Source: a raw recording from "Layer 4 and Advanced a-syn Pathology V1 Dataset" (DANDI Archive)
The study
Alpha-synuclein preformed fibrils, which seed Lewy-like aggregates, were injected into mouse primary visual cortex (V1). Neuronal calcium was imaged in vivo to follow layer 4 activity 3-6 months after injection and, in a separate Thy1-jRGECO1a line, activity at an advanced stage of pathology.

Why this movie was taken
It is one of many runs in the collection, a spontaneous activity run 4 months after injection in a live Scnn1a-Cre:GCaMP8s mouse. The file does not say whether this mouse received fibrils or was a control. GCaMP8s, targeted mainly to layer 4 excitatory neurons, brightens when they fire; it does not label aggregates. Left: two-photon fluorescence, fixed contrast. Right: same field, dF/F above each pixel's 30th percentile in this clip, black 0% to white +104%; fine speckle is noise and embossed edges are tissue motion. The clip is a 59.6 s excerpt (raw frames 1835-2434 of 3000, 10 Hz), four raw frames averaged into each of 150 frames, 0.4 s apart, so faster events are blurred. Frames were rigidly aligned (largest shift 2 px), downsized and smoothed; bleaching was not corrected. Spatial scale is not recorded; the view may be rotated or mirrored. The excerpt was not chosen for its content and may be uneventful.

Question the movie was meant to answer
What spontaneous calcium activity, if any, do the labelled V1 neurons show, and how is it distributed across cells and time?

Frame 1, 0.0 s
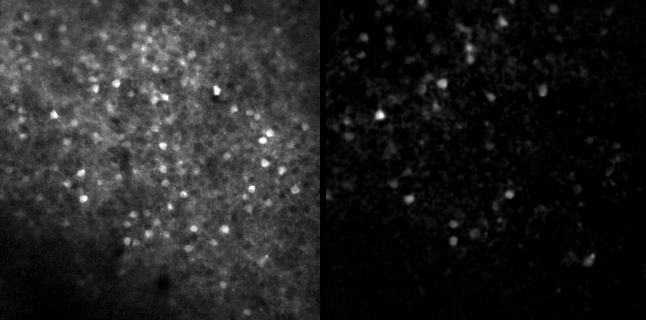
Layer 4 excitatory neurons of V1, the main cortical target of visual thalamic input, fill this field as a few dozen bright GCaMP8s-expressing cell bodies, many dimmer ones and a hazy neuropil of dendrites and axons. When such a neuron fires, calcium enters through voltage-gated channels and the sensor brightens; pumps and exchangers then clear the calcium, so brief spiking leaves a transient, and repeated spiking sums into a larger, longer one. In a spontaneous run, the drive probably comes from recurrent cortical connections, ongoing thalamic input and behavioural state. The run asks which cells fire, how often and whether together; fibril-seeded pathology could alter this, but this mouse's treatment is unknown and aggregates are not labelled.

At this moment activity is sparse and scattered. One neuron stands far above its own baseline, probably after a burst, while a minority of others, including two adjacent somata, show weaker elevations that could be small or decaying responses. Several of the brightest somata are nearly silent in dF/F, so their resting brightness probably reflects high expression or sustained calcium rather than a new event. Neuropil shows no field-wide rise, which argues against a large synchronous population event now. Dark gaps are probably blood vessels; the dim corner cannot be read as silent tissue.

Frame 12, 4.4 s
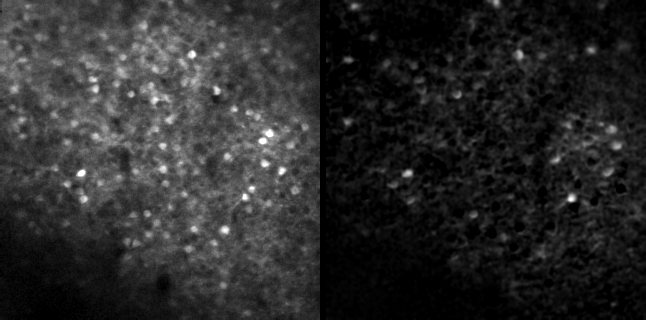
Activity shifts from scattered firing to a regional rise in part of the network, which a focal shift then begins to distort. Until about 2.8 s, individual layer 4 neurons take turns: the neuron that stood out at the start fades over roughly two seconds, another peaks near 1.6 s and declines, and a few neighbours across the field brighten as it does. This turnover fits separate bursts followed by calcium clearance.

From 3.2 s the neuropil brightens first around that newly active group, reaching about 15% above its usual level there by 4.4 s while the opposite corner of the field hardly changes. That uneven pattern favours real activity in local axons and dendrites. Two neurons burst at 3.6-4.4 s: one across the field, and a previously quiet one beside the active group, with a thin process, probably a dendrite. From 3.6 s, however, somata lose contrast against their surroundings and many become dark holes in dF/F, so the tissue is probably leaving the focal plane and these cells cannot be called silent. Arousal or movement could drive both changes, but behaviour is not shown.

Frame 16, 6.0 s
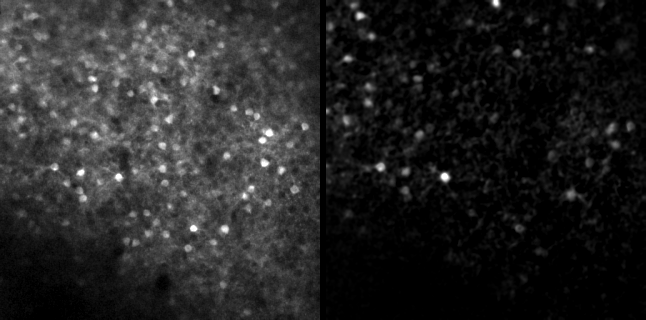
The network passes through a tissue displacement and returns to sparse, cell-by-cell firing, with activity shifting to the other side of the field. At 4.8 s the somata blur and turn into dark, rimmed holes in dF/F: their contrast falls about 17% below usual while the surrounding signal rises 13%, so much of the diffuse rise is probably defocused light and the dark cells were not reliably silent. Some of it is probably real, because neuropil around the active group is about 25% up while the opposite corner is only slightly raised, and at 5.6 s neuropil is still elevated although the somata are nearly back in focus. By 6.0 s it has fallen to its usual level.

In that group, two neighbouring neurons stay elevated through 5.2 s and then decline, consistent with calcium clearance. The neuron with the thin process is still weakly active once back in focus. A cell at the field's border bursts from 4.8 s and remains strong. On the opposite side, one neuron beside a probable vessel rises from weak at 5.6 s to one of the strongest responses at 6.0 s, probably a fresh burst, while a scattered set of somata there shows moderate elevations. Body movement could have both displaced the brain and raised arousal, but behaviour is not shown.

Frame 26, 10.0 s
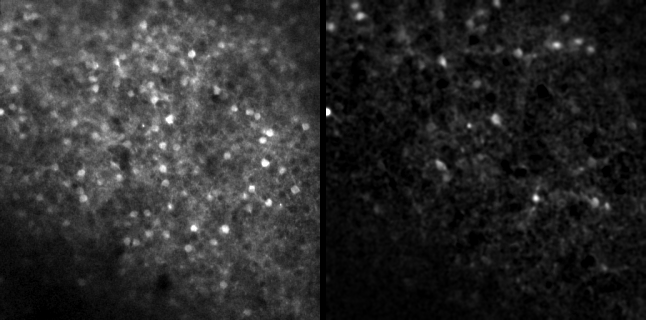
The vessel-side neuron's burst winds down while the whole network falls nearly quiet, then a different set of neurons lights up. That neuron stays strong through 6.8 s and fades over the next two seconds or so, with a small rebound near 8 s; GCaMP8s usually decays faster after brief firing, so continued, weakening spiking probably prolongs it. A second neuron, in the lower part of the field, flashes at 6.4 s and is nearly gone by 8.0 s, fitting one short burst. By 7.2 s few cells remain elevated and neuropil lies about 17% below its usual level across the field, with somata still in place and sharp, so shared input has probably dropped. Two cells near one edge stay elevated throughout, suggesting sustained or repeated firing.

From 8.0 s neuropil recovers and a cell at the border brightens and stays bright. By 8.8 s a small neuron with a thin process, probably a dendrite, is active too, and both persist through 10.0 s. A row of bright bodies dims at 8.8 s and returns by 9.6 s. By 10.0 s neuropil rises again across the field and a central neuron brightens. Dark, soma-sized holes appear, but most somata keep their contrast against the neuropil, so inactive cells probably stand out because the axons and dendrites around them have become more active; a focal shift is a weaker explanation this time.

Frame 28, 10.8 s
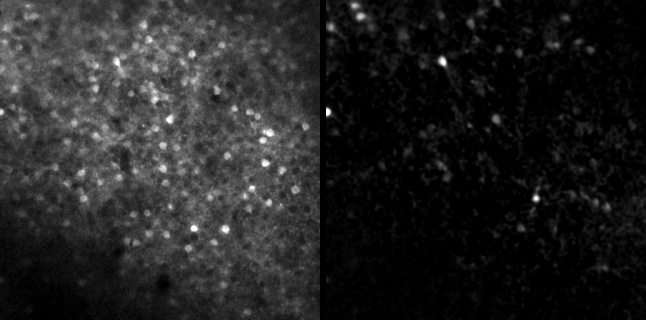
One neuron holds strong firing while much of the activity around it drops away. Its soma climbs between 10.0 and 10.4 s and keeps that level at 10.8 s, and a faint process, probably a dendrite, becomes visible leading from it. Because it stays high as the surrounding signal falls, new spikes probably keep replacing the calcium that is cleared.

Between 10.4 and 10.8 s the diffuse neuropil signal and the dark soma-sized holes largely disappear together. Soma contrast does not improve as they go, so this looks like the end of a brief shared rise in axons and dendrites more than a return to focus. The row of bright bodies and the small puncta dim in the same step, as parts of that shared signal might. The central neuron also drops but remains weakly elevated, so its own activity is probably decaying. The border cell and the small neuron with its process stay strong throughout, pointing to sustained or repeated firing in a few cells.

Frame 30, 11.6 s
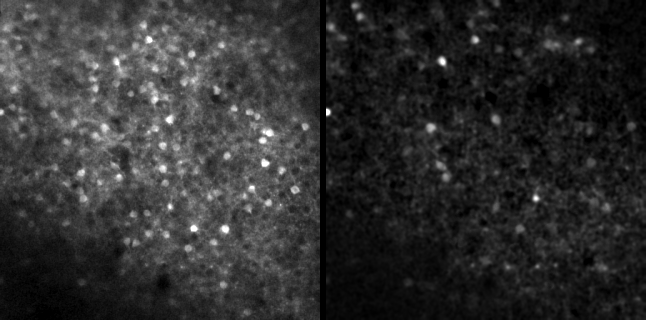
A new set of layer 4 neurons becomes active while the established ones hold their firing. One previously faint soma brightens by 11.2 s and further by 11.6 s, and two touching neighbours near it rise in parallel. Another neuron, near the strongly firing one, also steps up at 11.2 s and stays elevated. Their compact, cell-specific rises fit fresh spiking, and the near-simultaneous onset could reflect shared input, though 0.4 s sampling cannot establish it.

The diffuse neuropil signal also returns, about 8% above its usual level, together with the row of bright bodies and the small puncta that came and went around 10.0 s. The somata are, if anything, crisper than usual, so a focal shift is unlikely to explain this; a second wave of shared axonal and dendritic activity fits better. In other V1 recordings neuropil rises of this kind are coherent over at least 200 µm, far more than cell-to-cell activity [PMC5519560]. The strongest neuron and the border cell stay high, while the small neuron weakens slightly and its process fades, perhaps from slower firing.

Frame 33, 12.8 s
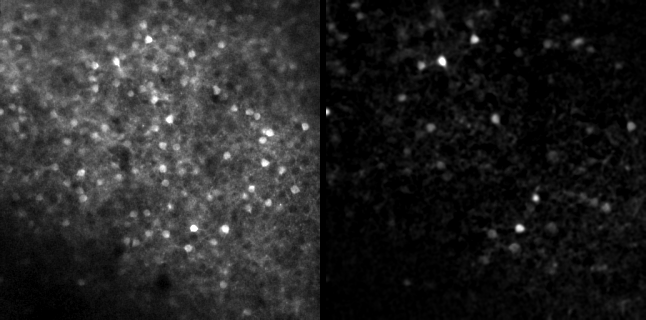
Firing passes from one small set of layer 4 neurons to another. A soma near the small neuron with the process, which flashed near 6.4 s and was only moderately active at 11.6 s, jumps within one 0.4 s step and stays near its peak through 12.8 s, probably a burst sustained by further spikes. Its onset coincides with embossed soma edges, a sign of slight sideways tissue motion, but its persistence once the field settles favours real activity. Two moderate neighbours also persist, whereas another, rim-like at 12.0 s, quickly weakens and may be partly displacement.

The central neuron strengthens again, a cell at the far edge rises by 12.4 s, and a neighbour of the strongest neuron joins at 12.8 s. Meanwhile the soma that peaked at 11.6 s fades over about a second, consistent with calcium clearance, and the touching pair drops sooner. The diffuse neuropil signal, puncta and most of the row fade too, while most somata keep their sharpness, so the shared axonal and dendritic activity is probably subsiding. The staggered onsets of the somata argue against one synchronous population event.

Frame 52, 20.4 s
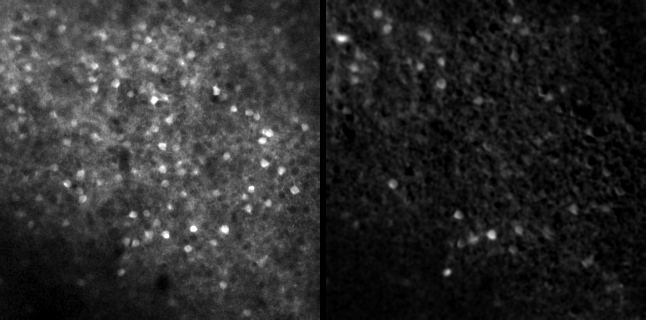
The long-running bursts wind down and firing passes to other layer 4 neurons. The strongest neuron stays high through 16.8 s, drops by 18.0 s and is weak by 19.2 s. Its neighbour strengthens by 14.0 s, then declines more unevenly. Elevation lasting this many seconds probably needs repeated spiking, since GCaMP8s generally decays faster after a brief burst. The far-edge cell peaks near 14.0 s and fades, while a bright soma across the field declines gradually after 15.2 s. These separate time courses argue against one shared switch-off.

By 15.2 s a corner neuron becomes active and remains elevated, while several other somata show modest responses. By 18.0 s the field is mostly quiet. At 20.4 s the corner neuron strengthens, and a small group beside the dim region brightens, including one previously faint soma. Their compact signals favour new firing, but embossed edges and diffuse signal elsewhere indicate renewed tissue motion, so the weaker rises are uncertain.

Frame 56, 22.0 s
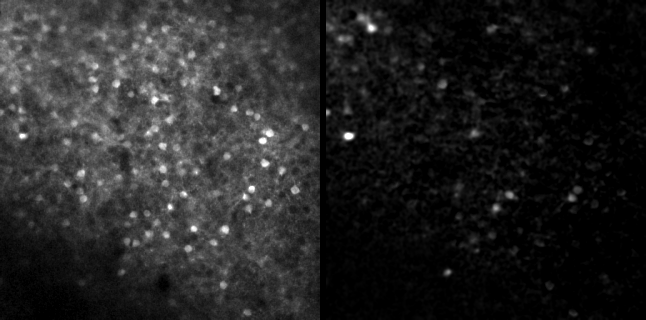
The layer 4 network hands its activity to a new set of neurons, led by one abrupt burst. A soma near the field's edge, inconspicuous at 20.8 s, is among the strongest responders by 21.2 s, peaks at 21.6 s and stays near that level at 22.0 s, so continued spiking probably keeps pace with calcium clearance. A faint process extends from it at 21.2-21.6 s, perhaps a dendrite.

The corner neuron weakens as close neighbours brighten from 21.2 s, and one of them remains strong. In the group beside the dim region, the brightest soma outlasts the embossed motion at 20.4 s, favouring real firing, then fades within about a second; the lowest cell declines more slowly. Farther away, a soma with a thin process, probably a dendrite, responds at 21.2 s and weakens by 22.0 s, when another neuron joins a nearby active cell. Several onsets cluster near 21.2 s, so shared input is possible, but diverging time courses and the quieter neuropil by 22.0 s argue against a population-wide event.

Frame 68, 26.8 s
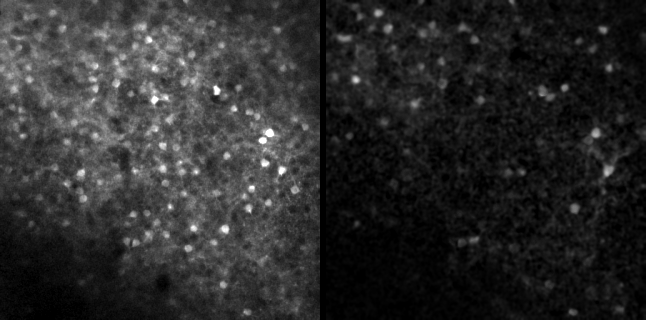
The strongest burst ends and firing spreads thinly over many layer 4 neurons, before a new burst begins on the opposite side. The edge soma stays near its peak through 22.8 s, then fades until it is faint by 26.0 s, as expected if spiking stops or slows and calcium is cleared. The corner pair declines more slowly, so later spikes probably prolong its signal.

Meanwhile, a central neuron brightens at 23.6 s with a thin process, probably a dendrite, and persists weakly after the process disappears. Across the field, one bright soma rises by 23.6 s, dips at 26.0 s and recovers, while a nearby cell holds a moderate elevation from 24.4 s, suggesting repeated firing.

By 26.8 s another neuron there brightens sharply together with branching processes, favouring a burst that also raises dendritic calcium. Several scattered somata rise too, and neuropil brightens by about 6% across the field. The tissue is in register and the somata are as sharp as at any time in the clip, so this is probably shared input to axons and dendrites and not a focal shift.

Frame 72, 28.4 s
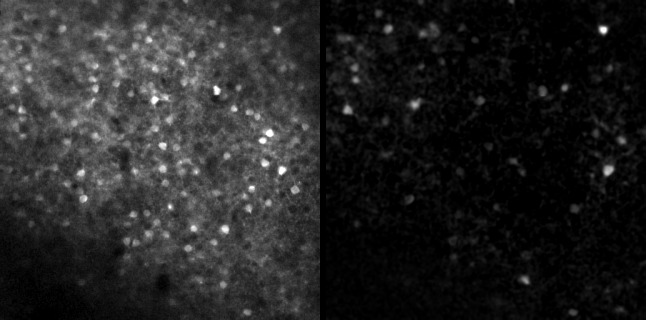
The opposite-side burst continues in its soma while firing begins in other, widely separated layer 4 neurons. The neuron with branching processes stays strongly elevated throughout, but its processes fade by about 27.6 s and show only faintly at 28.4 s. Thin dendrites generally clear calcium faster than somata; the neuropil dims in the same step, which also makes thin processes harder to see, whereas the tissue stays in register, so a focal shift is unlikely. A nearby neuron fades over the same interval, so the two do not share one time course.

A cell near the far corner, moderately active until 27.6 s, then climbs steeply through 28.4 s, as if added spikes outpace calcium clearance. Across the field, an edge neuron rises from 27.6 s and a second cell strengthens more gradually. Near the lower edge, another brightens with a short process by 28.4 s. One soma shows only a brief elevation at 27.2-27.6 s, probably weak firing.

Most of the diffuse signal is gone by 28.4 s, leaving compact, staggered responses that favour dispersed firing over a population-wide event.

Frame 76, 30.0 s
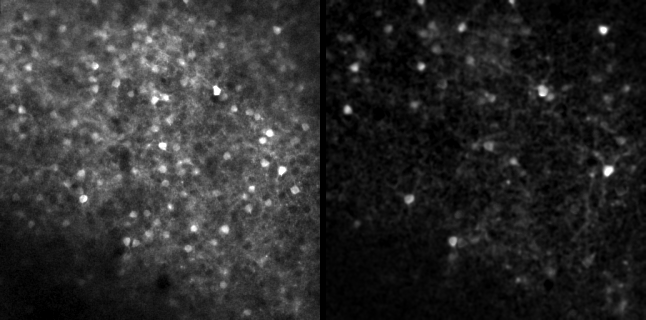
Firing spreads to more layer 4 neurons while two established bursts continue. The far-corner cell stays strong, and the neuron with branching processes regains those processes at 30.0 s as its soma intensifies, probably because renewed spiking raises dendritic calcium again. Meanwhile the lower-edge neuron fades within about a second.

New activity builds at different speeds. One neuron in the upper half climbs steadily from 28.4 s, with a touching neighbour brightening alongside it, as if spikes keep adding calcium faster than it is cleared. Another, faint at 29.2 s, jumps within 0.4 s and stays high, favouring an abrupt burst.

At 30.0 s several separate somata brighten together, including two beside the dim region, while neuropil and fine processes rise across much of the field. Somata keep their contrast and the tissue hardly moves, so this co-activation is probably real, recruited by shared input to cells, axons and dendrites. It is still partial: about one in seven of the neurons that respond anywhere in the clip is clearly elevated, and many somata show little response.

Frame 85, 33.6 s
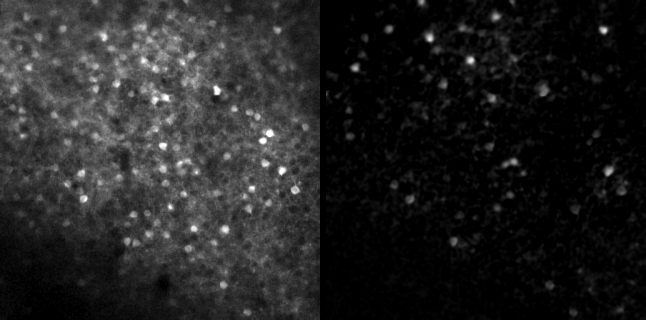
The shared activity peaks and collapses, and firing passes to a smaller set of layer 4 neurons. At 30.4 s the branching neuron and the upper neuron with a touching neighbour are both strong, each with processes radiating from the soma, and neuropil is about 11% above its usual level across the whole field. Somata are sharp and brighten too, so this is the clearest sign in the clip so far of a field-wide drive, probably synaptic input arriving through many axons. By 31.2 s the processes and neuropil have faded while both somata remain elevated, then dim further by 32.0 s, as expected if spiking slows and thin dendrites clear calcium before cell bodies. The far-corner cell barely declines, so its spiking probably continues.

A central soma with a thin process peaks around 32.0-32.4 s and fades; by 33.6 s its immediate neighbour is the brighter of the two. Toward the upper edge, one neuron climbs from 32.4 s, a second joins by 32.8 s and a third is strong by 33.6 s: staggered local recruitment, perhaps through recurrent connections. Several earlier responders partly regain signal by 33.6 s, probably from renewed, weaker firing.

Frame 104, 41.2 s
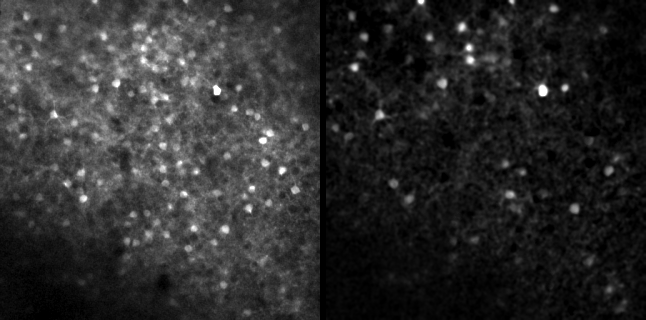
The network passes through a quieter stretch, then several layer 4 neurons begin strong bursts. The far-corner cell, strong at 33.6 s, declines over the next several seconds and is only weakly elevated by 41.2 s, so its long firing has probably ended. An edge soma flares at 34.4-34.8 s and declines from 35.2 s, fitting one brief burst, and a pair in the lower corner does the same near 37 s.

The upper neuron with the touching neighbour, which co-fired in the shared event at 30.4 s and lies beside a dark gap, stays moderately active and then dims at 38.8 s. By 40.0 s it is the strongest responder, with processes radiating from its soma. These fade by 41.2 s while the soma stays bright and neuropil is still high, again as if dendrites clear calcium first.

Two adjacent upper neurons, one a returning responder, strengthen from 40.0 to 41.2 s. Across the field the neuron that led at the start of the clip reappears at 41.2 s with branching processes, favouring a fresh burst. Neuropil rises first around the upper neurons, then more widely. Somata keep their contrast, so shared input is a better explanation than a focal shift, even where inactive cells appear as dark holes. Embossed texture at 34.8 and 38.8 s makes weaker changes then unreliable.

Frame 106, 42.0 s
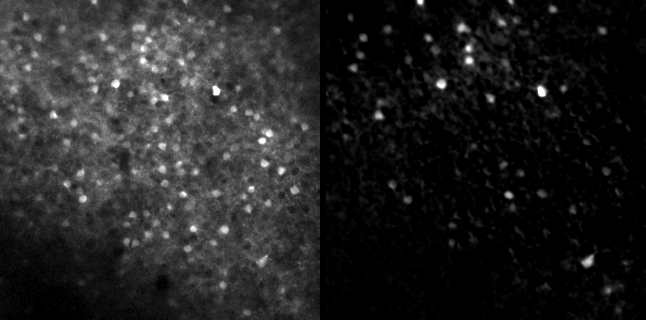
Firing continues in the established layer 4 neurons while a few widely separated cells join them and the shared neuropil signal falls away. The neuron beside the dark gap and the two adjacent upper neurons stay strong, so their spiking probably continues. The returning neuron with branching processes keeps a bright soma but loses its processes, while a close neighbour of the gap-side neuron and a soma farther down fade.

Near the lower corner, a neuron weakly elevated at 41.2 s climbs through 41.6 s to become one of the stronger responders, its soma tapering toward what may be a dendrite. An upper neuron already moderately active strengthens over the same steps, and a faint soma between it and the gap-side cell brightens more modestly. These progressive, compact rises favour added spikes.

Embossed streaks across much of the field show renewed sideways tissue motion, so the neuropil drop and a soma that brightens only briefly at 41.6 s cannot be read as purely neuronal. The opposing changes in separate cells still argue against a population-wide switch.

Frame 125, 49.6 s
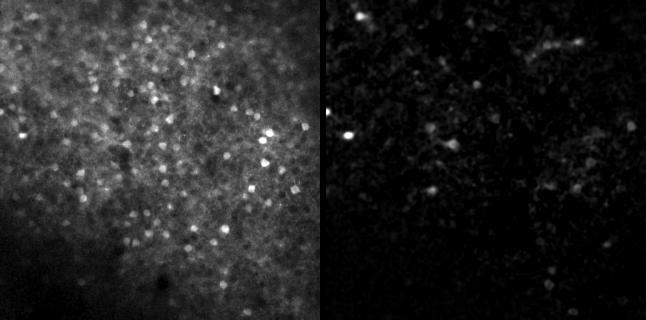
The layer 4 network falls from several strong bursts to near quiet, then restarts in different neurons. Near the dim region, a soma weak at 42.0 s is bursting by 43.2 s and fades by 45.6 s. Farther off, one neuron peaks at 43.2 s, then dims as its close neighbour rises at 44.0-44.4 s, so even adjacent cells keep separate timing.

The neuron beside the dark gap peaks again near 44.0 s, when its radiating processes return, probably a renewed burst that raises dendritic calcium; it is weak by 48.4 s. The upper pair and lower-corner neuron decline sooner. Spiking has probably slowed or stopped in each, letting calcium clear. From 45.6 to 48.4 s neuropil falls throughout the field, to about 22% below its usual level at 47.6 s, and almost no soma is clearly elevated. The somata stay in place and keep most of their contrast, so neither focus nor dimmer illumination readily explains it; this is probably a genuine pause in shared input like the one near 7 s, though longer.

By 48.4 s an edge soma and an upper-corner neuron are active, and both are strong at 49.6 s. A central soma with a short process joins more weakly. Elsewhere a long, beaded process brightens, running through the row of bright bodies seen near 10-12 s and ending at one of them, which may be its parent soma. Faint, patchy neuropil returns too.

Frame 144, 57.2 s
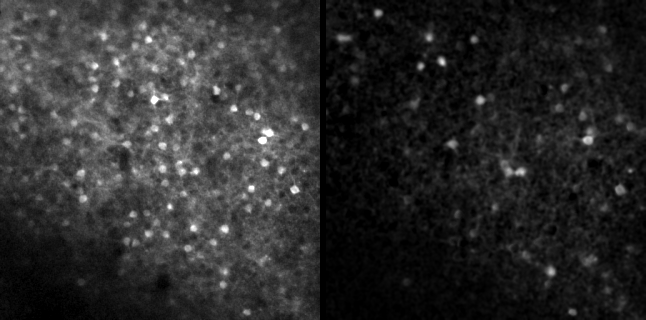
Firing moves through successive small sets of layer 4 neurons, then a local cluster lights up against rising neuropil. The upper-corner neuron fades by about 52 s and the edge soma by 53.6 s, consistent with calcium clearance after bursting, while the central soma, brightest near 51.2 s, weakens only gradually and is still active at 57.2 s, so it probably keeps spiking at a lower rate. The beaded process fades first, leaving the compact body at its end, which supports that body as its parent soma.

An upper neuron peaks at 52.0 s, dips and peaks again at 56.0 s, suggesting two bursts. Two nearby neurons become strong by 53.6 s, but one dims by 56.0 s while the other stays high, so their spiking diverges. At 56.4 s a neuron in the centre of the upper half peaks sharply, with thin processes on several sides, probably dendrites, beside a weaker touching neighbour; neuropil is low then, so this looks like a private burst.

By 57.2 s three adjacent central somata brighten together with thin processes, favouring shared local drive, and a cell across the field also flares. Neuropil jumps by about 11% within one step, more over that side than in the opposite corner. Somata keep their contrast, so this is probably real shared activity.

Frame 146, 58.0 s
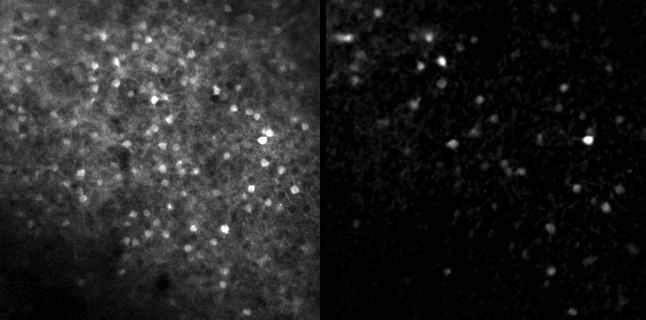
One neuron's burst intensifies while the shared central activity collapses, so firing narrows again to a few layer 4 cells. On the side of the field away from the dim region, the lower cell of a touching pair climbs quickly to become the strongest responder by 58.0 s, with a short process, probably a dendrite, still visible. Its partner dims meanwhile, so contact does not mean shared firing. Because this soma stays high as its surroundings darken, continued spikes probably replace the calcium being cleared.

The three central somata fade together and lose their processes by 57.6 s, consistent with a brief, jointly driven burst. Neuropil remains raised at 57.6 s and drops by 58.0 s, after the cluster has begun to fade. Somata stay equally sharp through the fall, so refocusing is an unlikely cause and widespread shared input lasting about half a second to a second is plausible. Against this fall, three separate cells below the pair brighten, one by 57.6 s and two more gradually, favouring new, moderate firing. An upper neuron also strengthens, and haze persists around its group, perhaps local neuropil activity.

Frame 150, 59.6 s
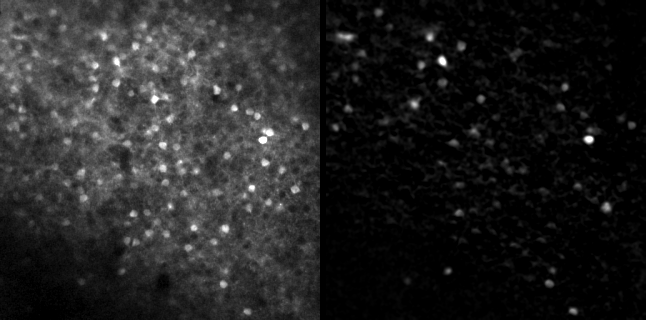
The excerpt ends with layer 4 firing sustained in a few scattered neurons. The lower cell of the touching pair stays near its peak while its process fades by 58.8 s, so spiking probably continues as the thinner dendrite clears. The upper neuron also stays strong. Of the three cells below the pair, only one strengthens, by 58.4 s, and holds before easing at 59.6 s; the other two dim, so their rise was probably brief, weak firing.

An edge soma on the opposite side appears at 58.8 s and declines within a second, fitting a short burst, while an upper neuron rises more modestly by 59.2 s. Embossed texture at 58.8 and 59.6 s, from sideways tissue motion, makes fainter responses unreliable.

Across the clip, somatic activity is sparse and mostly staggered, with bursts from about a second to many seconds. On top of it, neuropil rises and falls together across the field, most clearly near 30.4 s, with lulls near 7 s and 46-48 s. Defocus clearly dominates only around 4.8 s. None of this can be tied to synuclein pathology without the mouse's treatment.

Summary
Layer 4 excitatory neurons relay thalamic input within V1 and excite one another through recurrent connections. Spikes admit calcium, which brightens GCaMP8s until pumps and exchangers clear it.

Activity passed among small, scattered sets of cells. One neuron led at 0.0 s. A vessel-side cell burst near 6 s, the field went nearly quiet near 7 s, and another neuron stayed strong from about 10.4 to 16.8 s, probably through repeated spiking. After a quiet spell near 18 s, an edge neuron burst at 21.2-22.8 s. A neuron with branching processes became active at 26.8 s and peaked with a neighbouring group and field-wide neuropil at 30.4 s. Several strong bursts followed at 40-44 s, then near quiet until 48.4 s. Three adjacent somata brightened together at 57.2 s and collapsed by 58.0 s, leaving a few sustained responders at the end.

Around 4.8 s somata lost about 17% of their contrast, so tissue motion produced much of that apparent population activity. Later neuropil rises (10.0, 11.6, 26.8, 30.4 and 57.2 s) left the somata sharp and are probably mostly real.

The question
The movie answers it largely. At a typical moment about 10 of 127 responsive sites were elevated by more than 40% (range 0-24), dispersed across the field, with mostly staggered onsets and signals lasting about one to many seconds. Beneath this, neuropil rose and fell together across the field: about 11% above its usual level at 30.4 s, 17% below at 7.2 s and 22% below at 47.6 s. In other recordings of mouse V1, neuropil is likewise far more coherent than the cells [PMC5519560]. The 30.4 s event recruited somata too, but only a minority, so no all-cell synchronous event occurred. Spike rates and exact synchrony are not settled: sampling is 0.4 s, strong responses reach the display limit, behaviour is absent, and small axial shifts or slow changes in blood volume cannot be excluded. Nothing here bears on synuclein without the mouse's treatment.

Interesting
1. Seven of the eight sites clearly elevated at 0.0 s are elevated again at 42.0 s, and the two patterns correlate at 0.74, above 99% of frame pairs at least 10 s apart; shifting each cell's timing rarely gave more than 0.3. The resemblance between 26.8 and 59.6 s is much weaker (0.28). A recurring ensemble is possible; the fine structure of inactive tissue is no more alike at 0.0 and 42.0 s than at other times, but one repeat chosen after the fact gives modest confidence. Test the full recording against shuffled timing, with locomotion and pupil recorded.

2. Active neurons' processes dimmed before their somata (26.8-27.6, 30.4-31.2, 40.0-41.2 s), and in one neuron they returned near 44.0 s during the same long somatic response. Faster clearance in thin dendrites could explain this; in the first two cases neuropil fell at the same time and could have hidden them, but in the third it stayed high. Fast multi-plane imaging with a calcium-insensitive second fluorophore would separate clearance from focus.

3. One soma in the lower centre is among the brightest throughout, yet its dF/F never exceeds about 40%, while the similarly bright neuron beside it burst strongly at 12-17 s. High resting brightness therefore does not predict silence. The quiet cell may express much sensor, or hold raised calcium or steady firing, which the percentile baseline would hide. Lifetime calcium imaging or targeted recording could distinguish these, followed by aggregate staining if the mouse received fibrils.

